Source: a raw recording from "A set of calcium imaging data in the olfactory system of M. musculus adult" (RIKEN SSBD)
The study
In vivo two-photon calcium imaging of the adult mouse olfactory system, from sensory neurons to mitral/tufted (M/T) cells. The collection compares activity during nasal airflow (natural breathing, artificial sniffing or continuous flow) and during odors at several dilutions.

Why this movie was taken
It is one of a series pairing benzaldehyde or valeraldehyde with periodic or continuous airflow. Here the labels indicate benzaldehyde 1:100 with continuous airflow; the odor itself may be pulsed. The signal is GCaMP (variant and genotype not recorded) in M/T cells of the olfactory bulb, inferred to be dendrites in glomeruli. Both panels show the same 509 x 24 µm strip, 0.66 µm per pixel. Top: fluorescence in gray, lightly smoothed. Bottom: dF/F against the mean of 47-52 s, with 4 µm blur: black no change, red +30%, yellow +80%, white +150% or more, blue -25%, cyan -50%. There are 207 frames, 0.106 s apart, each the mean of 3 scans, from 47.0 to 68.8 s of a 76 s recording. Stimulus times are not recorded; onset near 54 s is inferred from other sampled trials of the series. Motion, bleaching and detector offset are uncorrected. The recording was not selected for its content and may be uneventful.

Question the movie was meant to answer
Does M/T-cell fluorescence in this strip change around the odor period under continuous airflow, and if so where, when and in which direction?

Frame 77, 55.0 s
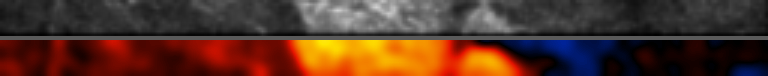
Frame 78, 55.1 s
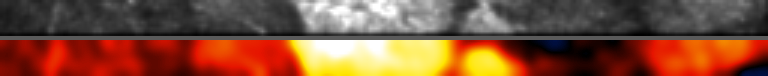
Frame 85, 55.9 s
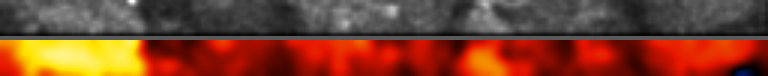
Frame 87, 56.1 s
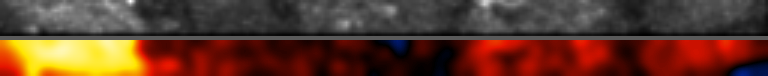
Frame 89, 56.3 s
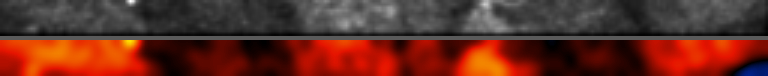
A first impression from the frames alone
The first glomerulus changes phase group during the train, from leading to synchronous to a later peak. At onset the first glomerulus fires with the early group (55.0 s), one to two frames before the near-end tufts. At the third pulse it still starts about one frame earlier (56.3-56.5 s). By 57.8 s both rise in the same frame. In the last burst the near-end tufts peak at 60.8-60.9 s, while the first glomerulus builds until 61.0-61.1 s and is still clearly high at 61.3 s. The far and compact patches keep their lead, so this is not a general timing drift. Progressive latency lengthening in one glomerulus could reflect sensory adaptation or growing feedforward inhibition, and it would change any latency code within a few pulses.

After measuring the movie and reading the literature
One glomerulus leads, skips, then fires late
During ten rapid benzaldehyde pulses, one patch of mouse olfactory-bulb output dendrites fires about 0.14 s before its neighbour on the first pulse, skips the second, leads again on the third, then fires with the neighbour and finally slightly after it, in all three benzaldehyde recordings opened, all apparently from one site.

The cause is untested: these movies hold no sensory-terminal imaging, dilution series, drug or stimulus trace, and all six appear to come from one site in one animal.

What is seen is clear. Several glomeruli lie in the strip, viewed through mitral/tufted dendrites. The near-end one gives ten evenly spaced responses, 0.607 s apart, although the label says continuous airflow, so the odor was probably pulsed. Against this clock the first-responding glomerulus leads by 138 ms on pulse 1 and 91 ms on pulse 3, stays within about 20 ms on pulses 5-9, and follows by 82 ms on the last pulse. Pulse 2 is missing: the signal simply decays to baseline while the neighbours respond. The sequence appears in 3 of 3 benzaldehyde movies, one with periodic airflow. The lead-to-lag switch appears in 0 of 3 valeraldehyde movies, where the same glomerulus lags throughout.

So the first reader saw a real change, but it is stepwise, not progressive; there is no trend over pulses 5-9. Nor is the far patch's lead constant. Some details are loose: pulse 4 differs among movies, the last-pulse lag is only 41 ms in the periodic-airflow movie, and there the compact reference also shifts.

Could processing have made it? Each frame averages three scans. A simulation with that averaging reads a constant latency back as constant. Bleed-through from the near-end patch is excluded by pulse 2. Motion is small and no frames repeat; a sub-region of the patch gives the same lags.

The leading explanation, at about even odds, is overdrive of sensitive sensory input. In the nearest paper opened, the most sensitive glomerulus activates first for weak odor, but with strong odor lags, collapses and rebounds; this is present in sensory terminals and survives block of feedback inhibition (PMC11633753). The large first response, lost pulse, recovery and late last burst fit. Against it, the skip reaches baseline but not below, and this patch also shows sniff-paced activity after valeraldehyde, so its special sensitivity to benzaldehyde is assumed. Lasting inhibition within the bulb is almost as likely. Ordinary sniff-to-sniff adaptation, 4-24 ms, is too small alone (PMC4672005).

What remains new, in the passages read, is the pulse-by-pulse sequence: skip, early return, then a step to a later phase. The probable source paper (Iwata and colleagues, 2017) could not be read and may plot these traces. Imaging sensory terminals over a dilution series with the same pulses would separate the two causes.

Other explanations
1. Inhibition in the bulb triggered by the big first response and outlasting one cycle (about 35%). For: silence while neighbours fire; patch-wide. Against: in the closest published case the adaptation is already in sensory terminals and survives GABA-B/D2 block. Not excluded; untestable here. 
2. Slow or small calcium signals, or the 3-scan averaging, shifting the half-rise (under 5%). Against: a simulation with 3-scan averaging, summed decay and falling amplitudes returns a constant -140 ms latency as -137 to -145 ms, and recovers a step. Its amplitudes and kinetics are assumed, and pulse 4 was simulated larger than measured. 
3. Light bleeding from near-end giving false synchrony (under 2%). Against: on pulse 2 near-end fires fully and the patch shows no rise in 3 of 3. 
4. Clock or reference drift (about 5%). Against: near-end minus compact is near 200 ms throughout in 145/144. For: it shifts in 147. 
5. Motion, focus, display (under 3%). Against: shift up to 3.5 px in x; the y jump follows the train; no duplicate frames. 
6. Faulty second odor pulse (under 5%). Against: near-end, compact and far respond to it. The first near-end interval is longer (6.4-6.7 against about 5.7 frames), so first-cycle timing does differ. 
7. Ordinary sniff-to-sniff adaptation: published median delays 4-24 ms by sniff seven, too small alone.

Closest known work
Nearest: PMC11633753 (opened; 2024). In mouse mitral/tufted glomeruli the most sensitive "primary" glomerulus activates first for weak odor; for strong odor it lags others, adapts rapidly to or below baseline and rebounds; the adaptation is present in sensory terminals and modelled as action-potential failure. Same: first-activating glomerulus, collapse, lag, rebound. Different: 3-60 s stimuli over a concentration series. Left as new, in the passages read: within one train at one dilution, a skipped pulse, re-entry in the early phase, then a stepwise move to a later phase. 
PMC4672005 (opened): M/T spikes in awake mice weaken and come later with repeated sniffs (medians 4.1 ms; 15.3-23.9 ms for sharp responses). Same direction, much smaller. 
PMC8059884 (opened): glutamate input to M/T glomeruli adapts, facilitates or is suppressed over inhalations. Same kind of glomerulus-specific change; phase switching not seen in the passages read. 
PMC6597857 (opened), PMC7378796 (opened): sniff-locked latency diversity; no across-cycle switch in the passages read. PMC8127944 (opened): odor plumes, not pulse-by-pulse phase. PMC8474650 (abstract only): the bulb contributes to odor adaptation.

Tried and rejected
Linear trend: rejected, flat over pulses 5-9. Kinetics and 3-scan averaging: rejected by simulation, within its assumptions. Bleed-through and a hidden second response: rejected. Saturation: up to 11% of pixels in the patch saturate at peak in 145 and 12% in 144, but the sub-ROI x 405-440 gives the same lags. Motion and duplicates: too small / none. My own claim that the far patch drifts the opposite way is kept for 145/144 only. Lingering odor as support for high sensitivity is downgraded, because the patch also has post-train activity after valeraldehyde. Deconvolved centroids were unusable on pulses 2 and 4. Some compact and far entries in a check came from the wrong cycle window; a check replaces them.

